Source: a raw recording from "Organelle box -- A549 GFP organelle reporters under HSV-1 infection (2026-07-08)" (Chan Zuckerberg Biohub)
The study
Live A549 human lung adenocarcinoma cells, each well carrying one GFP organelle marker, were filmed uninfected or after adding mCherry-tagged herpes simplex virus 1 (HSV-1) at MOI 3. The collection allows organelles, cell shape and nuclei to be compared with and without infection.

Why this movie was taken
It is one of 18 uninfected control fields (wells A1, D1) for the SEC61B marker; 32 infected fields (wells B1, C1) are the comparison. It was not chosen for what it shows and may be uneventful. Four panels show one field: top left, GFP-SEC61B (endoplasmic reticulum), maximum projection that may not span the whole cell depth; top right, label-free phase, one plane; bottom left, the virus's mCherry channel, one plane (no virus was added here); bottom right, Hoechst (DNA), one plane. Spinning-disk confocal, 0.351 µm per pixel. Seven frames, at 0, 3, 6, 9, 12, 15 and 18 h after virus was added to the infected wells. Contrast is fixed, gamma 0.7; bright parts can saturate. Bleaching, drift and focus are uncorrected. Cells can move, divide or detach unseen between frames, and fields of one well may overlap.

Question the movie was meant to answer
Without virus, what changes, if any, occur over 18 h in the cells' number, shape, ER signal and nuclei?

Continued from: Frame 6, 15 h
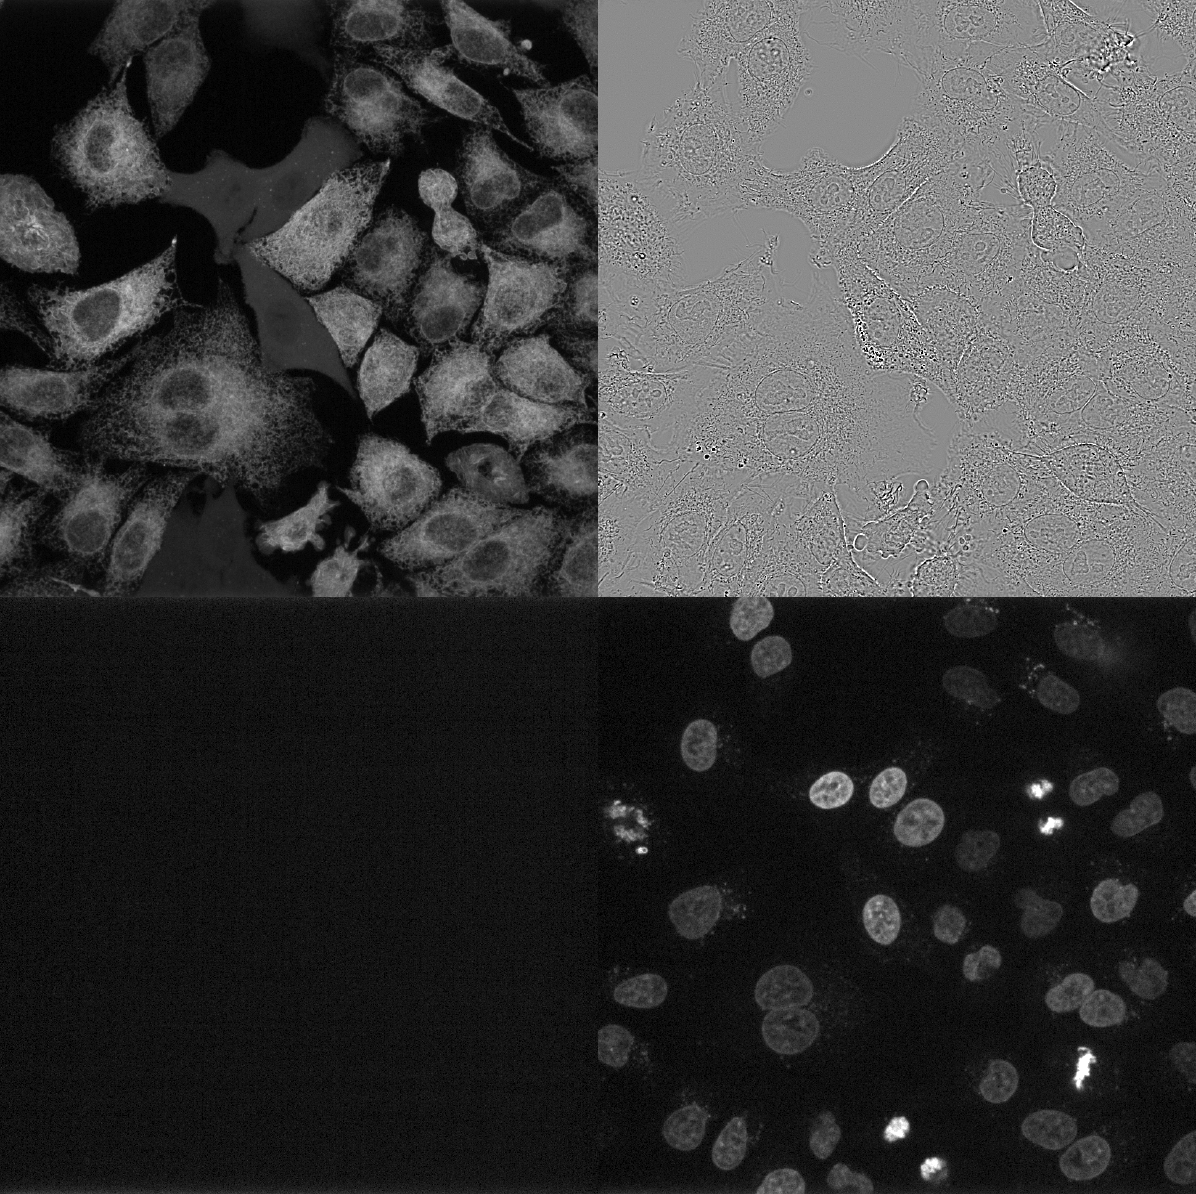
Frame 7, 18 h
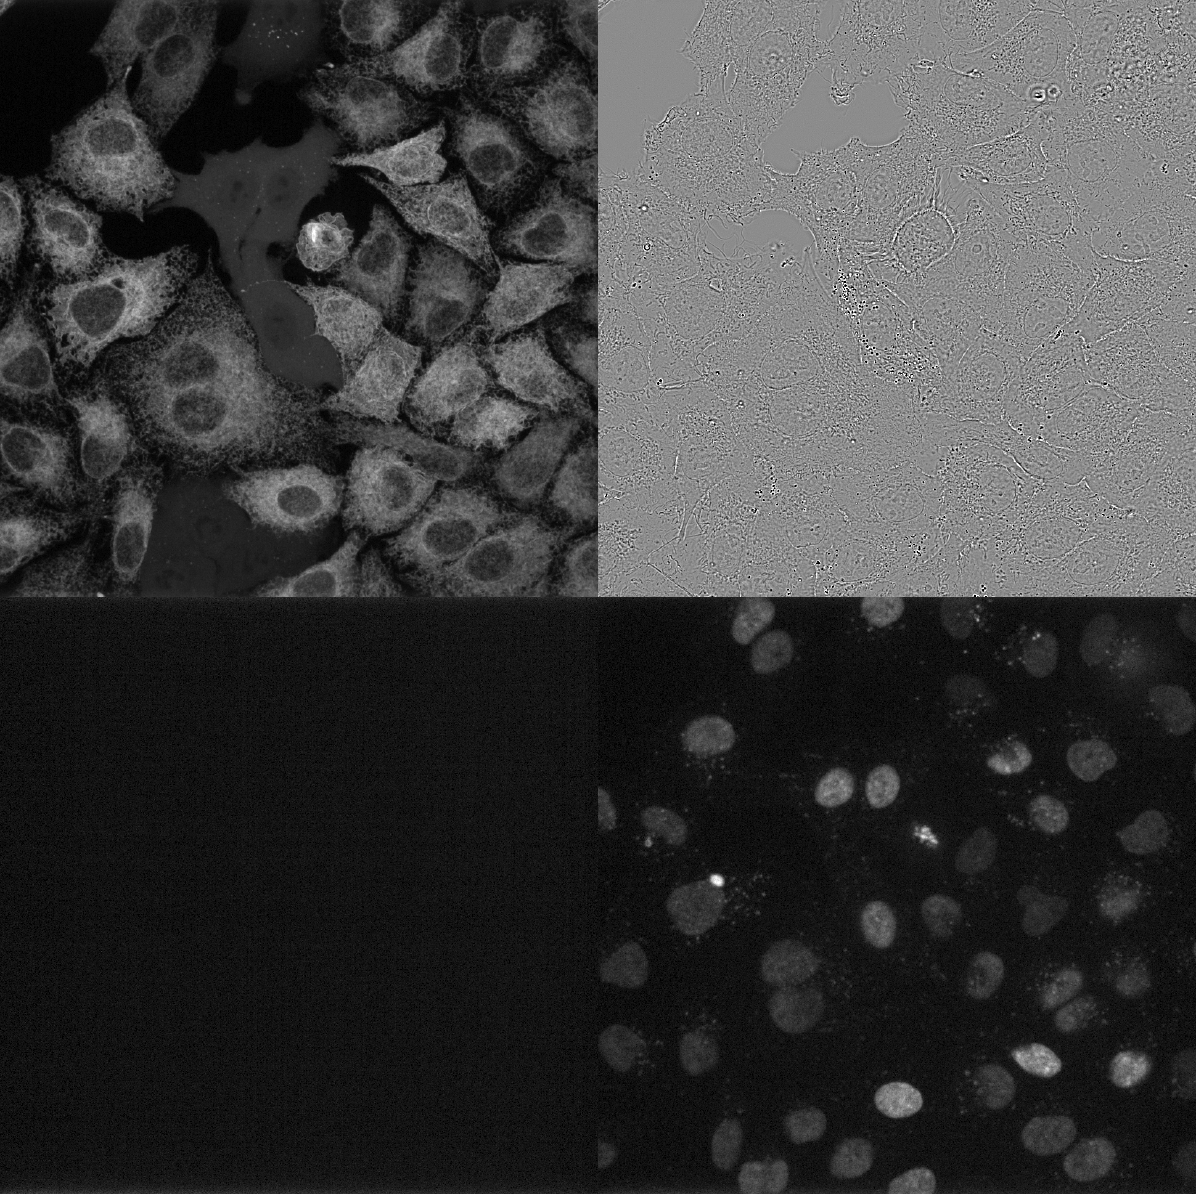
The four divisions still in progress at 15 h have all finished, so these uninfected cells complete mitosis and respread within 3 h. The left-edge prometaphase cell is now two cells, and the waisted pair has flattened into two angular neighbours. The blebbing pair has become spread cells with smooth nuclei, confirming division rather than death. The metaphase cell has apparently given two daughters, both SEC61B-dim, so weak reporter level was inherited. Their nuclei are still among the brightest, so Hoechst loading probably differs between cells as well as DNA content.

Another cell has entered mitosis beside the reporter-weak cells: its bright 15 h nucleus is now condensed chromosomes, its body has rounded, and its ER is gathered into bright folds, probably prometaphase. The slit between the upper reporter-weak nuclei now extends about 19 µm, as between two closely pressed daughters.

Near the left edge, a compact Hoechst-bright body beside a nucleus lies by an ER-free hole, perhaps engulfed apoptotic DNA; a micronucleus is possible. The ragged corpse has lost its outline, but granules and blurred DNA remain over the neighbouring cells, so it has not cleared.

Division and spreading have filled much of the open space. Interphase ER remains networked, including around the still-undivided binucleate cell's nuclei. Softer nuclear texture is probably focus; mCherry stays at background.

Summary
Uninfected A549 cells grew, migrated and divided over 18 h, and the area covered by cells rose from about 43% to 89% of the field. GFP-SEC61B showed that interphase ER stayed a network around each nucleus, extending and withdrawing with the cell edge. Mitotic cells rounded, condensed their chromosomes and gathered or excluded ER around them; daughters inherited ER and respread.

Probably three divisions occurred by 3 h. From 6 to 9 h spreading and migration dominated, with no new mitotic figures seen. Probably three more divisions took place by 12 h. Between 12 and 15 h about five others probably finished, while four cells were caught between prometaphase and late cytokinesis, the most in any sampled frame. All four were complete by 18 h, when another cell was in probable prometaphase. Division in bursts may be chance in so small a population sampled every 3 h.

One granular cell at 12 h had become ragged debris by 15 h, so probably died; granules and blurred DNA still lay over its neighbours at 18 h. A large binucleate cell spread widely without dividing.

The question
Partly answered. Nuclei in the field rose from roughly 28 at 0 h to 38 at 12 h and about 48 at 18 h, mostly through division, though cells also crossed the edges. Shape changed through spreading, migration, crowding and temporary mitotic rounding (0, 3, 12, 15 and 18 h). Interphase ER showed no lasting collapse or fragmentation; its clear rearrangements were mitotic (15 and 18 h). Median ER signal within reporter-positive areas fell by about 20%, as in a control field from another well, so bleaching, thinner cells or a changing cell mix could explain it. Nuclei condensed, divided and reformed. Median Hoechst roughly halved by 3 h and fell by about 70% overall, which could reflect dye loss, bleaching, focus or cell height rather than DNA. mCherry stayed at background throughout. Rounding, bright compact DNA and occasional death therefore occur without virus. One field cannot give reliable rates, and 3 h sampling misses short events.

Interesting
1. The binucleate cell stayed undivided for 18 h while neighbours divided, and its nuclei grew by about half by 15 h. A mononucleate neighbour's nucleus grew as much, so flattening or ordinary growth may explain the size. Tetraploid arrest is possible: A549 has wild-type p53 (PMC6835885), and failed cytokinesis activates p53 in these cells (PMC5287111), although arrest after failed division is disputed (PMC554097). A long cycle would look the same. Non-division is fairly certain, arrest is not. Longer tracking with FUCCI and p21 staining would test it.

2. The upper reporter-weak cell gained two nuclei by 3 h. A dark slit opened between them at 12 h, reached the margin at 15 h and was about 19 µm long at 18 h, so two closely pressed daughters are more likely than one binucleate cell. Moderate confidence, because no complete boundary is resolved. A membrane marker with z-stacks, or photobleaching across the pair, would decide.

3. A small Hoechst-bright body lay beside the same left-side nucleus from 0 to 12 h and beside its prometaphase chromosomes at 15 h. At 18 h a dimmer body lay near one daughter, while a larger, brighter one lay in the neighbouring cell. It may be a micronucleus or engulfed DNA carried into mitosis; whether it passed to a daughter or the neighbour is unknown. Low confidence, because identity across 3 h gaps is inferred. Faster imaging with lamin B1, cGAS and LAMP1 markers would distinguish these.

